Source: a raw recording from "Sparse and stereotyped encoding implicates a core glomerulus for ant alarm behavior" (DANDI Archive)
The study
The authors image odour-evoked calcium responses in the antennal lobe (the brain's first smell centre) of living clonal raider ants (Ooceraea biroi), and ask how alarm pheromones are represented across glomeruli and how alike this is between individuals.

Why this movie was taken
It is one of many recordings of ants given alarm pheromones, general odorants or paraffin oil (negative control); it was not picked for what it shows and may be uneventful. A worker 92-99 days into adulthood expresses GCaMP6s in olfactory sensory neurons (ObirOrco-QF2, 15xQUAS-GCaMP6s; also ie1-DsRed); axons brighten as calcium rises. 12% 4-methyl-3-heptanol is given from 2.3 to 7.3 s. Right antennal lobe, up lateral, right anterior (picture may be rotated or mirrored). Left: fluorescence, dim planes brightened. Right: largest dF/F among planes against the first two volumes, black 0% or less to white +150%; falls are not shown, and movement or depth drift can cause speckle, patches or bright edges. Maximum projection of 8 of 33 planes, 35-140 µm deep, so depth is lost; sideways movement corrected per plane, bleaching not. 40 volumes, about 1.2 s apart, 0-47.18 s; 0.385 µm per pixel.

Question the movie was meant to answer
Does fluorescence in the antennal lobe change around the odour pulse, and if so where, when and for how long?

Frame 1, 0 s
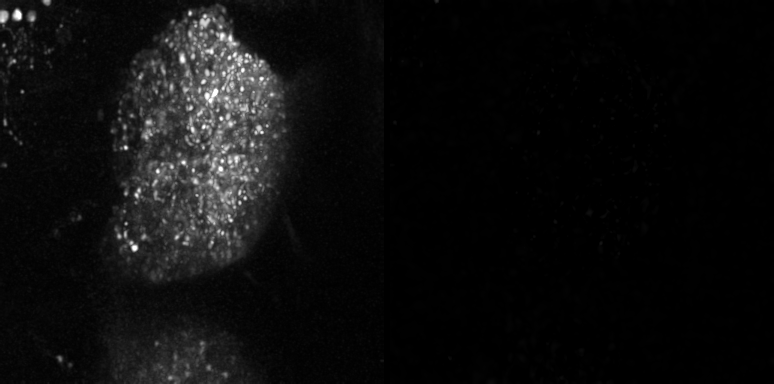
The antennal lobe here is at rest, before the odour arrives, and it is visible because olfactory sensory neurons fill it with GCaMP6s-bearing axons. Their cell bodies sit in the antenna. There, odorant receptors paired with the co-receptor Orco form odour-gated cation channels, and the resulting spikes travel to the lobe and open calcium channels in the axon terminals. In insects generally, neurons sharing a receptor converge on the same glomerulus, where they drive projection neurons and are modulated by local interneurons. Clonal raider ants have about 500 glomeruli, so an odour could be encoded by a few of them or by many.

The test is 4-methyl-3-heptanol, a known alarm pheromone of this species, due at 2.3 s. Only sensory input is reported, not the output of projection neurons.

Resting fluorescence outlines the oval lobe, with bright puncta and short strands that are probably axon bundles and terminal swellings; in places they curve around rounded, glomerulus-like domains. This brightness reflects indicator amount and baseline calcium, so bright spots need not be active. The dF/F map is nearly black, as expected because this volume helps define the baseline. A dimmer labelled region lies medially; its identity is unclear.

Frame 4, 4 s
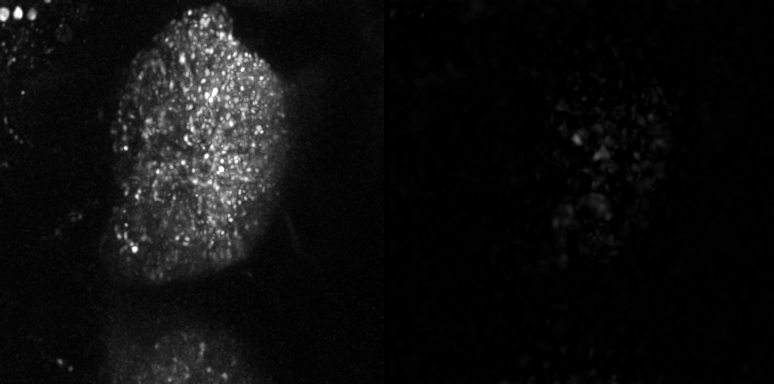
Calcium appears to rise in a few sensory axon terminals near the lobe's centre, but this is too early to credit confidently to 4-methyl-3-heptanol. Two compact central spots reach about +35 to +45% by 4 s. They and weaker patches along the anterior side are already present in the volume taken as the valves switch, leaving almost no time for odour to reach the antenna, drive receptors and load terminals with calcium. With this olfactometer, responses usually start about a second or more after the pulse begins (PMC11265976).

Spontaneous firing or a small tissue shift at valve switching could produce these spots. In a second trial of this odour in the same ant, they do not recur, although the imaged depth may differ slightly. Rounded patches on the medial side strengthen in the last volume only.

The dark map before the pulse is weak evidence of quiet, because those two volumes define the baseline; fine speckle also appears at this moment in other trials. The posterior half stays mostly dark.

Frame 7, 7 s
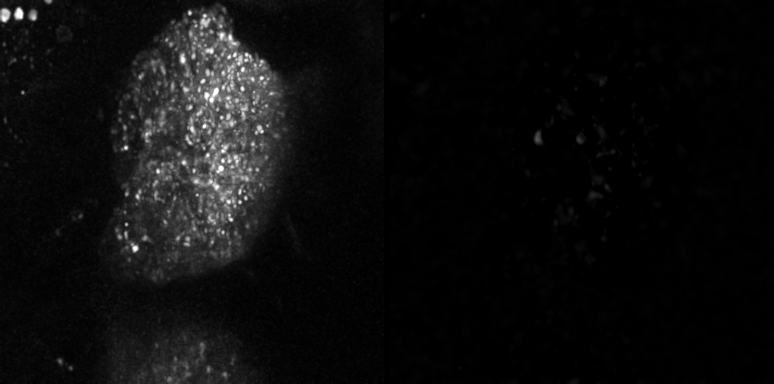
The central terminals that brightened around valve opening are already losing their signal while 4-methyl-3-heptanol is still being delivered. The more posterior focus, beside a curved domain of axons, holds near +42% at 5 s and falls to about +15% at 7 s; its neighbour fades faster, to about +6%. Most anterior speckle dims as well.

If these terminals were driven by odour, receptor adaptation or presynaptic inhibition could explain a fall before the pulse ends. But their input was never clearly tied to the odour, so the decline is equally what a brief spontaneous burst or a passing tissue shift would leave, and it is poor evidence for adaptation. Resting puncta also change appearance around 5-6 s.

The broad medial patches fall at 5 s, partly return at 6 s and weaken again, a flicker too quick for GCaMP6s, which decays slowly. A compact spot appears at 7 s, posterior to the foci; one volume cannot separate calcium from movement. No strong response stands out yet.

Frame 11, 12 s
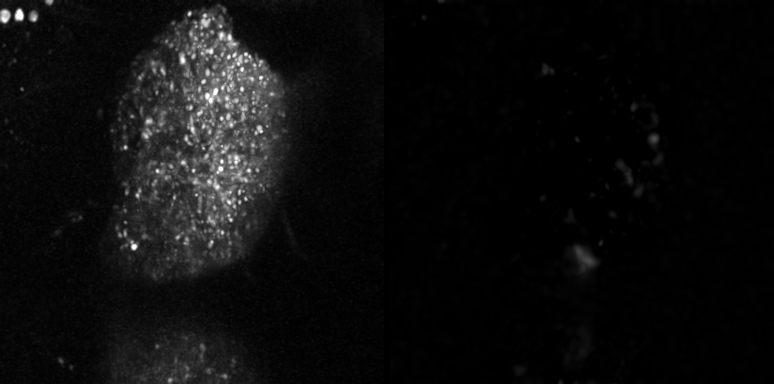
Sensory terminals at the lobe's medial margin now brighten, and this is the first signal here that looks like a response to 4-methyl-3-heptanol. A broad patch emerges at 8 s, about 6 s after the valves opened, and reaches about +35% by 11-12 s. A rounded spot at the anterior margin appears at 10 s and climbs to about +33%.

A second trial of this odour in the same ant brightens both places within a volume or two of these times. The ketone alarm pheromone brightens neither; it lights other sites in that ant, the strongest reaching half its peak at about 8 s. The repeat in place and timing favours odour-driven input over drift, and the delay is probably odour transit plus slow calcium build-up. The patch, about 11 by 5 µm, could be one glomerulus; the spot, about 3.5 µm, is more like part of one.

A faint rise accompanies the patch in the separate medial region. The central focus shrinks to a trace, and the spot first seen at 7 s thins to a crescent and vanishes.

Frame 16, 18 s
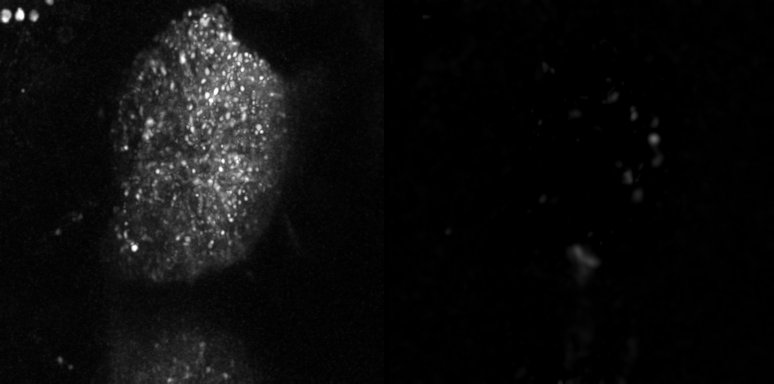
Input to the two sites that probably respond to 4-methyl-3-heptanol persists well after the pulse. The medial-margin patch holds near +30%, just past its maximum, while the rounded anterior-margin spot is still growing, from about +35% to about +45%. The lobe as a whole slowly dims by bleaching, so these local rises run against that trend.

An outlasting signal needs no drift to explain it. In the same ant, the ketone alarm pheromone gives a strong response elsewhere in the lobe that also lasts more than ten seconds after its pulse. Odour lingering at the antenna, continued receptor firing or slow calcium clearance could each sustain it; this recording cannot separate them. In fruit flies, sensory axons can likewise show prolonged activity after an odour ends (PMC5960692).

The irregular neighbours of the anterior spot shrink to compact dots, and are less certain. The separate medial region keeps a faint signal in step with the patch. The early central focus is gone by 18 s.

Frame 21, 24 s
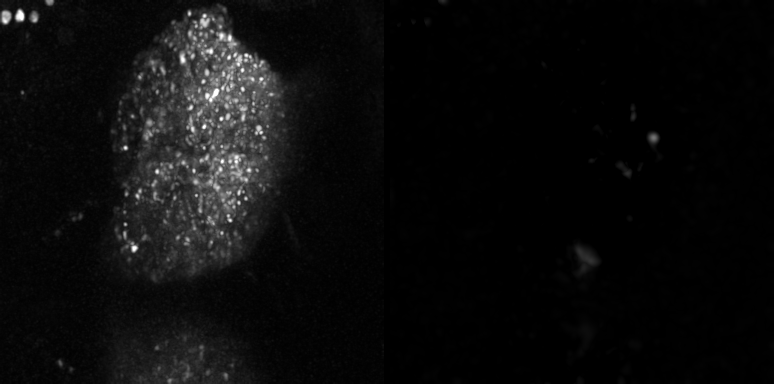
The two sites probably driven by 4-methyl-3-heptanol now diverge. Calcium in the anterior-margin terminals is at its strongest so far, fluctuating around +50 to +70%, about 12-17 s after the pulse ended, while the medial-margin patch slips below +30% and becomes a little more compact. The difference suggests separate axon populations, with receptors or calcium clearance of different speed, although depth movement adds scatter.

The anterior spot grows in one fixed place beside unchanged bright axon swellings. In the second trial of this odour in the same ant, a spot rises at the same position beside the same swellings and also outlasts the pulse by many seconds. A sustained response is therefore likelier than a displaced punctum.

Its small neighbours come and go irregularly at 19-24 s, faster than GCaMP6s should allow, so those are probably displaced puncta. Signal in the separate medial region weakens gradually along with the patch. The early central focus stays absent.

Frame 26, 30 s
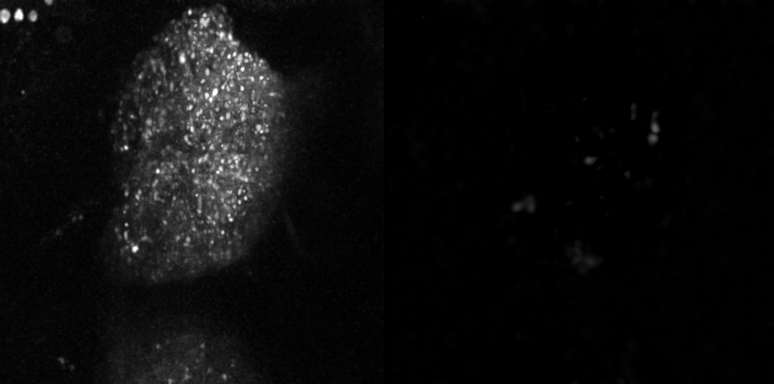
The two sites linked to 4-methyl-3-heptanol are now declining, as terminals clear their calcium. The medial-margin patch falls from about +18% to +11%, under a third of its maximum, and loosens; faint signal in the separate medial region fades with it. The anterior-margin spot drops to around +40% but stays compact. Such gradual, parallel decay fits fading sensory drive better than drift reversing.

A companion beside the anterior spot appears at 27 s and reaches almost the same strength by 30 s, so the two form a short chain along the lobe's edge. It starts about 20 s after the odour ended, and could be a spontaneously active axon or a displaced one.

Posterior terminals, dark until now, show a new rise. A two-part patch is barely detectable at 28 s and brightest at 30 s, while a small spot near the lobe's centre strengthens. This delay makes a direct odour response unlikely. Spontaneous input is possible, because insect olfactory neurons also fire without odour, but movement is not excluded.

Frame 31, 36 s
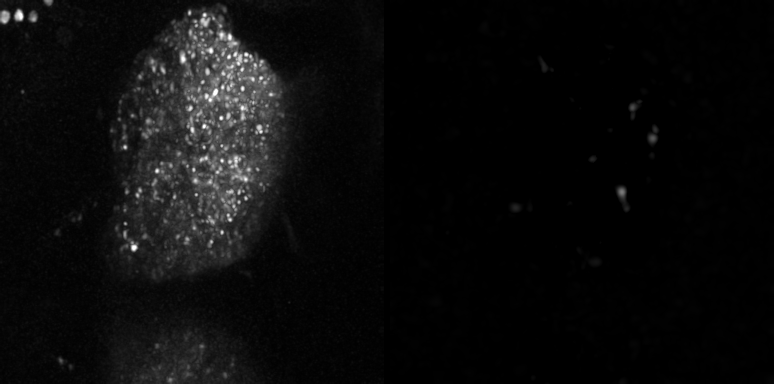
The odour-linked signals keep dwindling: calcium in the medial-margin terminals reaches baseline by 34-36 s, the tail of a gradual fall, while the anterior-margin spot stays near +35%. These terminals are still partly loaded almost 30 s after 4-methyl-3-heptanol ended, a slow clearance or lingering drive.

A compact signal with a narrow tail appears in the anterior lobe, toward its medial side, at 34 s and climbs to about +50% by 35-36 s. Resting structure elsewhere does not jump at that moment, so a lobe-wide depth shift is not the obvious cause. The tail suggests a single axon strand ending in a swelling, which could have fired spontaneously or moved locally. Another spot near the anterior margin strengthens over the same seconds.

The posterior patch peaks at 30 s, loses about half its strength by 34 s and then levels off. A brief spontaneous rise should have decayed further, so calcium clearance explains it only partly. Nothing ties either late signal to the odour.

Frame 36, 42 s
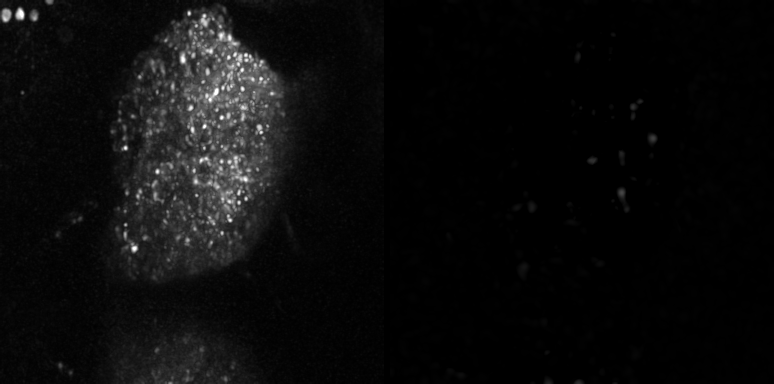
The sensory terminals show no new widespread response, but one site linked to 4-methyl-3-heptanol has not fully recovered. The anterior-margin spot holds near +25% from 38 to 42 s, under half its peak, over 30 s after the odour ended; the medial-margin patch is at baseline. Calcium in the anterior terminals therefore clears much more slowly, or their drive lingers longer.

The tailed anterior signal drops from about +50% to about +30% with its shape largely kept, so a single axon strand slowly losing calcium is possible. A small central spot peaks at 40 s and then weakens by about half, probably spontaneous input or movement.

The posterior patch lingers as a faint, shifting pair, and another faint patch appears medial to it at 41 s. Its changing outline makes simple calcium clearance less convincing there.

Movement is still present: resting structure changes most at 38-39 s, and bright bodies outside the lobe give matching dots at 38 s only.

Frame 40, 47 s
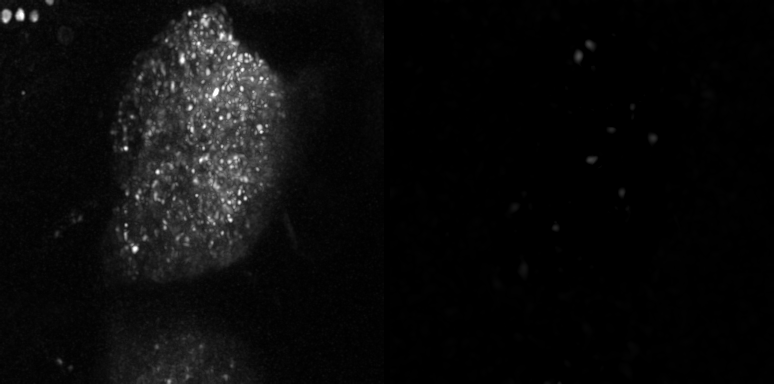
The sensory terminals end the recording without another broad response, about 40 s after 4-methyl-3-heptanol stopped. The anterior-margin spot dips at 44 s and returns to about +20%, a remnant of the input that began near 10 s; the medial-margin patch remains at baseline.

Two adjacent spots near the lateral pole strengthen from 45 s and are still bright at 47 s. One or two glomeruli could be receiving spontaneous input, but a small tissue shift could also produce them, and the movie ends before their decay can be tested. The central spot doubles at 46 s and falls back, while a spot between it and the anterior margin peaks at 45 s and fades. The tailed anterior signal loses its tail and shrinks to a dot.

Overall, the best evidence for odour-driven input is the medial-margin patch and the anterior-margin spot. Both rose 6-8 s after valve opening, decayed gradually and recur in another trial of this ant. The two central foci at onset do not recur. Recruitment looks sparse, but drift and limited planes leave the number of glomeruli open.

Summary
Olfactory sensory neurons with Orco-containing receptors send GCaMP6s-labelled axons from the antenna into the antennal lobe. Odour-driven spikes open calcium channels in their terminals, so brightening reports input to glomeruli, not projection-neuron output. Two compact central foci rose as the valves switched, at 2-4 s, and faded by 7-12 s. They came almost too early for odour and did not recur in a second trial of this ant, so they are probably spontaneous input or movement.

The likelier response to 4-methyl-3-heptanol began later. A patch at the medial margin rose from 8 s, reached about +35% at 11-13 s and faded to baseline by about 35 s. A rounded spot at the anterior margin rose from 10 s, peaked at about +60% near 20-23 s and still kept about +20% at 47 s. Both recur at the same places, with similar onset, in the second trial. The ketone alarm pheromone does not excite either in this ant. Later spots (a posterior patch at 30 s, a tailed anterior signal at 34 s, lateral spots from 45 s) have no clear link to the odour. No widespread response was detectable.

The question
Yes, probably. Fluorescence rose at the medial and anterior margins of the lobe, starting 6-8 s after valve opening and outlasting the pulse: the patch stayed above half its maximum until about 25 s and the spot until about 36 s. Notes 3 to 6 carry this evidence; the repeat in the same ant and the ketone contrast support it. Sparse activity agrees with published work, in which only a few of about 500 glomeruli respond to alarm pheromones (PMC11265976). Confidence is moderate: no paraffin-oil trial was compared, imaged depth differs slightly between trials, the baseline is only two volumes, and movement, projection and hidden decreases prevent counting or naming glomeruli. Eight planes may also miss others.

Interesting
1. The response starts late and outlasts the 5 s pulse, and the anterior spot outlasts the medial patch. Slow odour arrival and clearance, continued receptor firing or slow calcium removal could each explain this. In the same ant, the strongest ketone site also rises to half its maximum at about 8 s and stays above half until about 24 s, so slow kinetics are not special to these sites. Measuring odour at the antenna, recording antennal spikes and varying pulse length would separate the causes.

2. The medial and anterior sites respond to the alcohol but not, in one trial, to the ketone, although the ketone was given at a higher concentration. Receptors selective for the alcohol are a plausible guess; a glomerulus responding to the alcohol and not the ketone has been described in this species (PMC11265976), but these sites were not matched to it. Concentration series of both odours, with faster volumes over all planes, would test it.

3. The separate labelled region lies medially and brightens faintly in step with the medial patch at 10-25 s. It could be the opposite antennal lobe receiving the same odour through the other antenna; scattered light or shared movement could also contribute, and its identity is a guess. Wider-field imaging and one-sided antennal stimulation would test this.

